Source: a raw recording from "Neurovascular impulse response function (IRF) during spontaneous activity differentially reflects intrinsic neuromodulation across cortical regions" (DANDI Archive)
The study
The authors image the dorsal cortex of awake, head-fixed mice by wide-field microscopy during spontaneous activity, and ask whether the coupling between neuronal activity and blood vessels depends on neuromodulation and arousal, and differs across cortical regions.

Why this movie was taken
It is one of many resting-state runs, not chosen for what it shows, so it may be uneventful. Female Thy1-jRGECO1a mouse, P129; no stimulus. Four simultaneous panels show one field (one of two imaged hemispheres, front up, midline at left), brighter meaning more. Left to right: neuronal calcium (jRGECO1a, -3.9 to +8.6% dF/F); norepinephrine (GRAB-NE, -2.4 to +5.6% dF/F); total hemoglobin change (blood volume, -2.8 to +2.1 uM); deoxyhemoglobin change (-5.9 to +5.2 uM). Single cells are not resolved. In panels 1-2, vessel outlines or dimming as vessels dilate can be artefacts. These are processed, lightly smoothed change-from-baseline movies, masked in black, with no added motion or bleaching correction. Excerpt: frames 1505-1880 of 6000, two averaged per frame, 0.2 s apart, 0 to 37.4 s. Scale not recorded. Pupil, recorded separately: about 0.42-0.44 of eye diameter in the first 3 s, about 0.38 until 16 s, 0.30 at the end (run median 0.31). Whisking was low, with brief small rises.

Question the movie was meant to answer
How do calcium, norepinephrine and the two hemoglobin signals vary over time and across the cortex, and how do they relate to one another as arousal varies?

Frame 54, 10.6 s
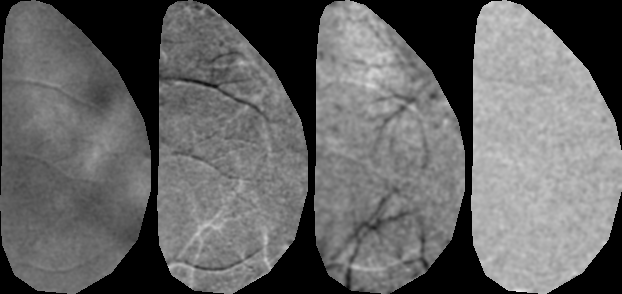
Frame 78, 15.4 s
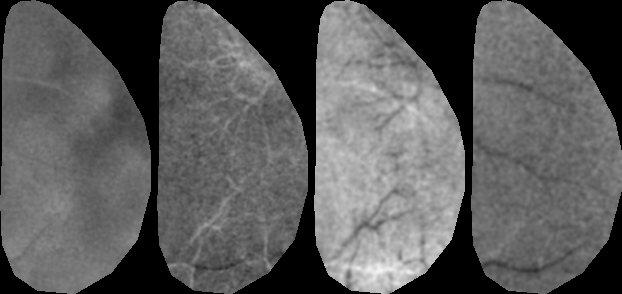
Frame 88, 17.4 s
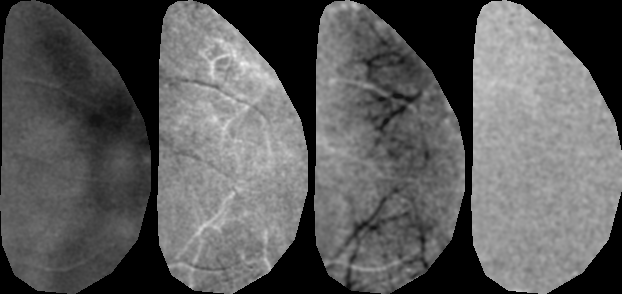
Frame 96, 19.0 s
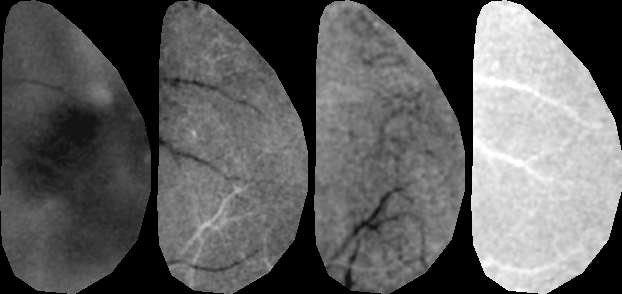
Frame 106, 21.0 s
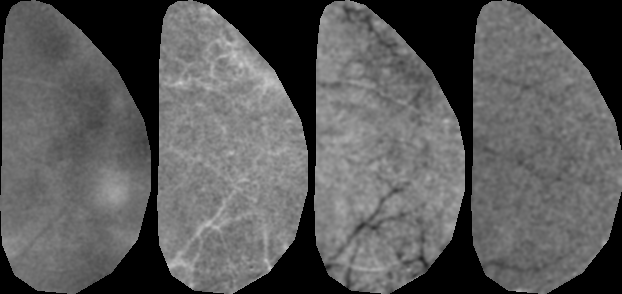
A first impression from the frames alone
A small anterolateral population and the adjoining lateral cortex repeatedly take opposite states. Seen: when lateral neurons fire strongly (11.6, 21.8, 24.4 s) or a central-lateral band fires (32.0, 36.2 s), the same small anterolateral patch is dark or leaves a notch. When that patch fires hardest (18.0, 26.2, 26.6, 27.6 s), nearby central or lateral cortex is dim or deeply silent. The notes describe these moments singly, not as one recurring opposition. Established: neighbouring motor and sensory territories can inhibit each other through long-range input to local interneurons. Inference: this may be a push-pull pair, perhaps orofacial motor against whisker somatosensory cortex. Counterexamples are 6.0 and 37.4 s, when both are active, so it would be conditional. It also matters for blood, because the arterial branches beside the patch tend to narrow around its silences.

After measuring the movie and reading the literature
One patch dips after neighbour's bursts, once
In resting mouse cortex a small front-side patch did not see-saw with its neighbour, but in this one recording it dipped within about half a second of 6 of 9 bursts in the neighbouring region, and a second recording of the same mouse did not show this.

What fails comes first. In the other run of the same mouse, the patch was low after only 3 of 9 lateral bursts (p=0.315), and none of four movies from other animals showed the effect convincingly. The decisive tests, whole 6000-frame runs, atlas registration and silencing, could not be done.

The first reader saw a small anterolateral patch and neighbouring lateral cortex repeatedly in opposite states. Some moments are as described: at 11.6, 21.8 and 24.4 s the patch is low while lateral cortex is high, and at 18.0 s the reverse. At 26.6 s both are up, and at 36.2 s both are low.

As a simultaneous, two-way opposition it does not hold. Before any subtraction the patch correlates positively with every pixel in both runs of this mouse, and its correlation with lateral cortex (+0.22; +0.05 in the reader's window) is never below surrogates. At 9 lateral peaks the patch is low in 4, middling in 3 and high in 2; at 10 patch peaks lateral cortex is low in 4 and high in 3. The test would detect an opposition of 0.5 SD, not one of 0.3. Subtracting the mean creates negative lobes, but typical distant pairs show them too.

A delayed, one-way version does hold in this clip. Within 0.2-0.6 s of lateral peaks the patch was low in 6 of 9 cases (base rate 0.30, p=0.006), for every one of 150 jittered regions, and in 4 of 4 events outside the reader's list. The dip is focal: the lowest point of the whole map lies on the patch. Weaker peaks give less (6 of 17). The reverse, lateral cortex after patch peaks, is not significant (p=0.17). The patch and the lag were chosen after looking, many tests were run, and several events are close together, so the p value is optimistic.

Two-frame averaging and smoothing cannot easily create a delayed focal dip, and it survives without drift removal; choosing a 37 s excerpt could. A haemodynamic cause is unlikely at this delay but was not regressed out. Timing and place are seen; inhibition, shared input or a movement sequence are untested, and area names are inferred.

A firmer side result: anteromedial cortex joins lateral bursts and exceeds the patch in 8 of 9 and 10 of 11 events in this mouse's two runs, but 5 of 7 in another mouse.

The nearest paper, PMC8285666, shows a whisker stimulus followed by a transient drop in tongue-jaw cortex in trained mice. A spontaneous counterpart would be the only new part; one clip of one mouse makes it a lead.

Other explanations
1) Real one-way, state-dependent reduction of the patch after lateral bursts (about 20%). For: 6 of 9, focal map minimum, precedent after whisker stimuli (PMC8285666). Against: 3 of 9 in the same mouse's other run. Cause (inhibition, shared subcortical drive, or a movement sequence) is untested; trial-by-trial movement was not examined. 2) Reciprocal push-pull (about 3%): reverse direction p=0.17 here and positive in the other run (z=+0.42). 3) Negative lobes from subtracting the brain-wide mean or judging against surroundings: shown to arise in all six movies, typical of distant pairs (patch-lateral -0.15 v median -0.12); this explains blue lobes but not the delayed dip, which needs no subtraction. 4) Vessel or haemodynamic artefact (about 2%): the dip comes at 0.2-0.6 s and calcium swings are -4 to +8%; direct regression of HbT was not done. 5) Clipping: only 2 frames floor-clipped in each ROI.

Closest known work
PMC8285666 (opened), nearest: wide-field calcium; a whisker deflection activates wS1/wS2, then tongue/jaw S1/M1 transiently decreases, enhanced by learning and confirmed in tjM1 spiking. Same: burst in a whisker-like lateral area, then a focal dip in front of it. Different: stimulus-evoked in trained mice, atlas-registered and replicated; here spontaneous, no task, one clip. Left as new: only a possible spontaneous counterpart. PMC5648115 (opened): awake calcium connectivity is spatially specific, with strong anterior-posterior anticorrelation under anaesthesia but not awake; used global-signal regression; no event-lag test of this patch. PMC10102016 (opened): whisker motor cortex drives S1 excitatory and inhibitory neurons before a stimulus; the opposite direction. PMC6859494 (not opened, search entry): wS1 and tjM1 in a task; PMC8285666 says tjM1 was activated there.

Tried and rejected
First version of this report called the finding not real; the lag test run on re-check forced a change. Rejected: sustained negative seed lobe; symmetric discordance; patch peaks silencing lateral cortex; mean-subtracted lobes as evidence. Lagged continuous correlation is only weakly negative (lateral leading 0.2-0.8 s: -0.07 to -0.15 here, +0.10 to -0.10 in the other run), so the dip is confined to events. Patch-lateral coupling falls in the lowest 3% of equally distant pairs by zero-lag event value. A check stopped with an error partway through the third movie, rec_16124013; checks covered it. Not possible: full runs, atlas, silencing. Not done: HbT regression, event-by-event whisking.

